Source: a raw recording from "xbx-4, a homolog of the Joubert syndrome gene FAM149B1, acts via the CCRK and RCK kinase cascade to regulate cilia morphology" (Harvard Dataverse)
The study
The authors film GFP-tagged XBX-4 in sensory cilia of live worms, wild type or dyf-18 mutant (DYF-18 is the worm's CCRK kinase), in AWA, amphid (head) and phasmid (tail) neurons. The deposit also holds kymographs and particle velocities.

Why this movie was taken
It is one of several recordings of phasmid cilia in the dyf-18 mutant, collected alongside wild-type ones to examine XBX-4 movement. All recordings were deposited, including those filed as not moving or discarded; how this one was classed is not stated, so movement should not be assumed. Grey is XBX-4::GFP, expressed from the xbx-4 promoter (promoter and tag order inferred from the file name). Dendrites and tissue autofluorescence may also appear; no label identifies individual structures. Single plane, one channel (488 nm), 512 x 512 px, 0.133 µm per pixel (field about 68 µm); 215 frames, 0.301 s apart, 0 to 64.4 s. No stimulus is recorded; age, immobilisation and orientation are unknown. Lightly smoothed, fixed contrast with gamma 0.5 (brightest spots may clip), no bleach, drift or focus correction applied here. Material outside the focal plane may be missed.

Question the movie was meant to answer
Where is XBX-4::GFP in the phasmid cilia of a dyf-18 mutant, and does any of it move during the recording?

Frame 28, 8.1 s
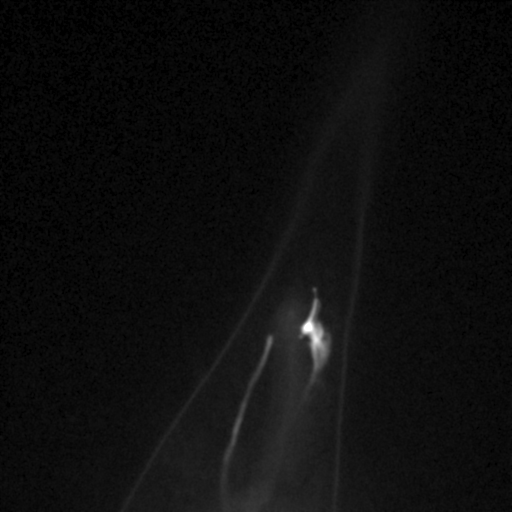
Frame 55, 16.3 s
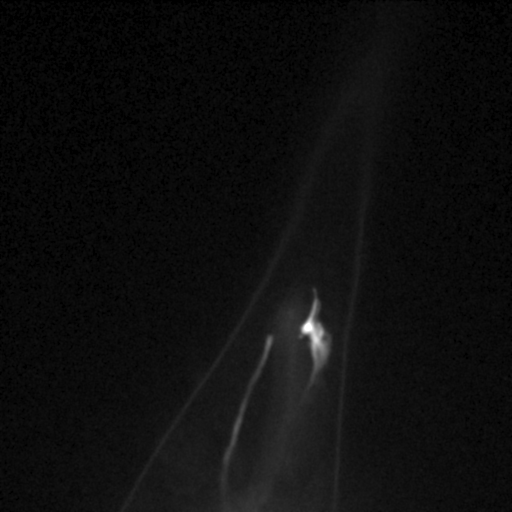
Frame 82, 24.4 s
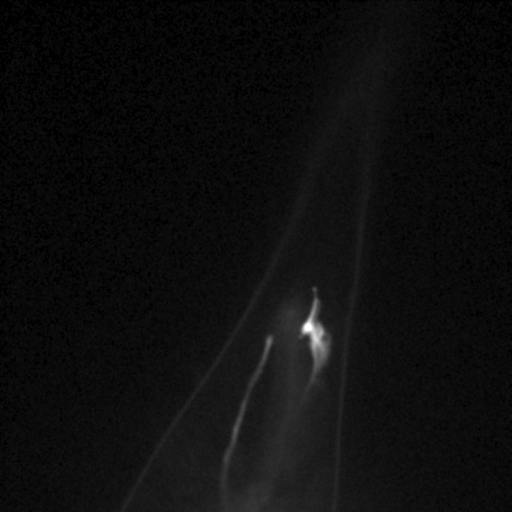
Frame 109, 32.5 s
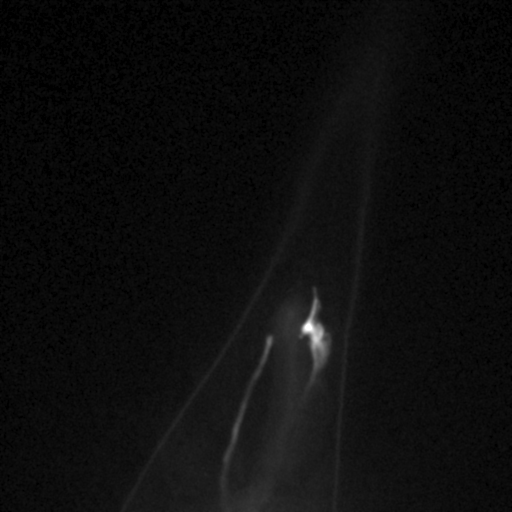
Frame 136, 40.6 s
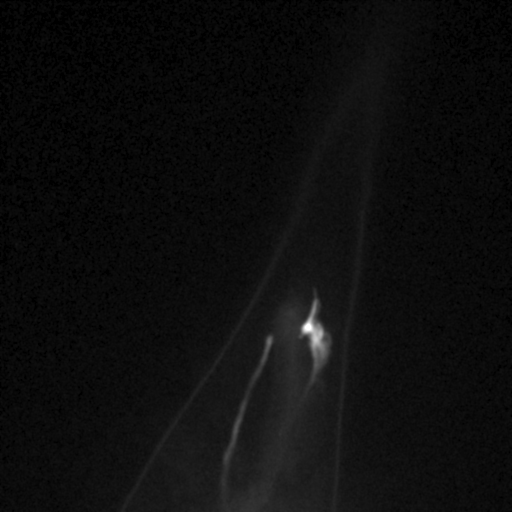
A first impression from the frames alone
The tip pool of XBX-4::GFP repeatedly fills and empties in a dyf-18 mutant, on top of a standing pool. Frames and notes: the knob is faintest near 14, 40 and 60 s and recovers each time. It can halve within about 4 s while the neighbouring shaft and the long process hardly change. Several recoveries follow a patch arriving along the process. Inference: XBX-4 is delivered by anterograde IFT, held at the tip and then released, so tip turnover persists without DYF-18. The deep minima are about 20 to 26 s apart, which could hint at batch release, but three minima cannot establish a rhythm. Alternatives are local tilting of the tip alone, or irregular train arrival with diffusive loss.

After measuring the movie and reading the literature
A ciliary tip spot fades and returns
In one worm sensory cilium lacking the kinase DYF-18, a spot of the cilium protein XBX-4 at the tip faded to about half its brightness three times in a minute and came back, but what drives this remains unknown and six other cilia did not do it as strongly.

A small knob of XBX-4::GFP sits at the end of one dyf-18 phasmid cilium. The reader saw it dim near 14, 40 and 60 s. The pixels agree in all three cases: minima at 14.4, 40.6 and 59.9 s, each about half the bright level after bleach correction, with falls lasting 2-4 s. This is well above noise and is not shared by the shaft, the long process or the cuticle.

Two of the three events are confined to the tip. In the third the stalk dims too and the knob lies slightly to one side. Knob width and drift also correlate moderately with brightness. The loss is as large in a wide box as in the knob box, so lateral blur is not enough, but an axial tilt of the last 0.8 um remains possible. Image processing is an unlikely source: this movie was not motion-aligned here, is a single plane without projection, and the knob is far from clipping. The light smoothing and assumed gamma change the depth of the dip, not its existence.

The mechanism is not established. Signal does move tipward in this cilium. Projected forward it resembles the knob (r 0.59) and the reverse projection does not, yet after correcting for nine settings p is 0.083. Seven of eleven rises follow a shaft patch where 4.7 are expected, and none of the three deep recoveries does. Uneven delivery to a leaky tip is my leading inference, at about 0.45, and IFT as carrier is untested. Batch release has no support: no backward wave, no ejected spot, no significant rhythm (p 0.09). The 'standing pool' fails too: the tip peak is gone in two minima and flat in the third.

None of six other cilia in five movies shows it as strongly, so I claim nothing about dyf-18 mutants as a group. The boxes and tip shapes differ, so that absence is itself soft. The distal segment also seemed to lengthen by 0.24 um in 57 s, which tilt could mimic.

The authors analysed movement in these recordings; their paper was unreadable. The nearest opened paper shows seconds-long tip residence and stochastic departure of IFT trains in Chlamydomonas. Nine searches found no report of repeated XBX-4 tip emptying. What remains is one well-measured flickering tip with no proven cause. A tip-only bleach and a co-imaged inert marker would decide it.

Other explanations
1) Local tilt or defocus of the last ~0.8 um: about 0.27. For: knob widens as it dims, drift correlations, sideways shift and stalk dimming in the third minimum, no inert marker, single plane. Against: stalk steady in 2 of 3 minima, no shared sideways shift, wide-box loss; optical sectioning is unknown, so wide-box loss cannot exclude axial movement.
2) Brief shortening and regrowth of the end: about 0.15. For: half-maximum edge retreats about 1 px (0.13 um) in 2 of 3 minima. Against: not in the third, and knob fading alone moves that edge.
3) Regulated rhythmic batch release: about 0.05. Autocorrelation 0.57 at 27 s but p 0.09; no retrograde signal after falls at any of 6 sites (r <=0.22, all below null).
4) Vesicle shedding: about 0.03. Falls last seconds; no ejected spot (maximum 0.59, control region 0.48). Fast or out-of-plane loss is not excluded.
5) Bleaching, flicker, whole-field focus, saturation or duplicate frames: below 0.05.

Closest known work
Nearest opened: PMC5662288 (passages read). Chlamydomonas IFT trains accumulate at the tip, rest for seconds and depart stochastically. Same: a second-scale tip store. Differs: organism, IFT proteins, single trains resolved. What is left as new: only that one XBX-4::GFP tip spot halves and recovers repeatedly in a dyf-18 cilium.
PMC9300729 (passages read): OCR-2 in C. elegans phasmid cilia peaks at the tip, by IFT and diffusion. Same cilia, different protein; no repeated emptying in the passages read.
PMC8492061 (passages read): ciliary tips shed vesicles within seconds. Rival, not seen here.
PMC9391949 (passages read): XBX-4, DYF-18, DYF-5 order and cilium length; no matched passage on tip dynamics. PMC13126320 (passages read): xbx-4 behaviour only.
PMC11412320 and PMC8500422 (abstracts only): the CCRK/Mak/ICK pathway regulates tip turnaround.
PMC8692433: tried, not readable.

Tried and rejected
Rejected as causes: bleaching, flicker, whole-field focus, duplicate frames. Not supported: arrival of patches (corrected p 0.083; 7 of 11 rises vs 4.7 by chance; 0 of 3 deep recoveries), rhythm (p 0.09), retrograde bolus (0 of 6 sites), ejected spot, standing pool, repetition (0 of 6 other cilia).
My first draft quoted the best of nine settings (p<0.01); a check corrects it.
Method limits: the direction analysis finds a visible case, d186 (tipward 9.9, retrograde 4.1, null 4.7), but in w199 and both w205 cilia both directions exceed the scrambled level and in d192 and d175 retrograde is larger. Movement or alignment jitter may contribute there.

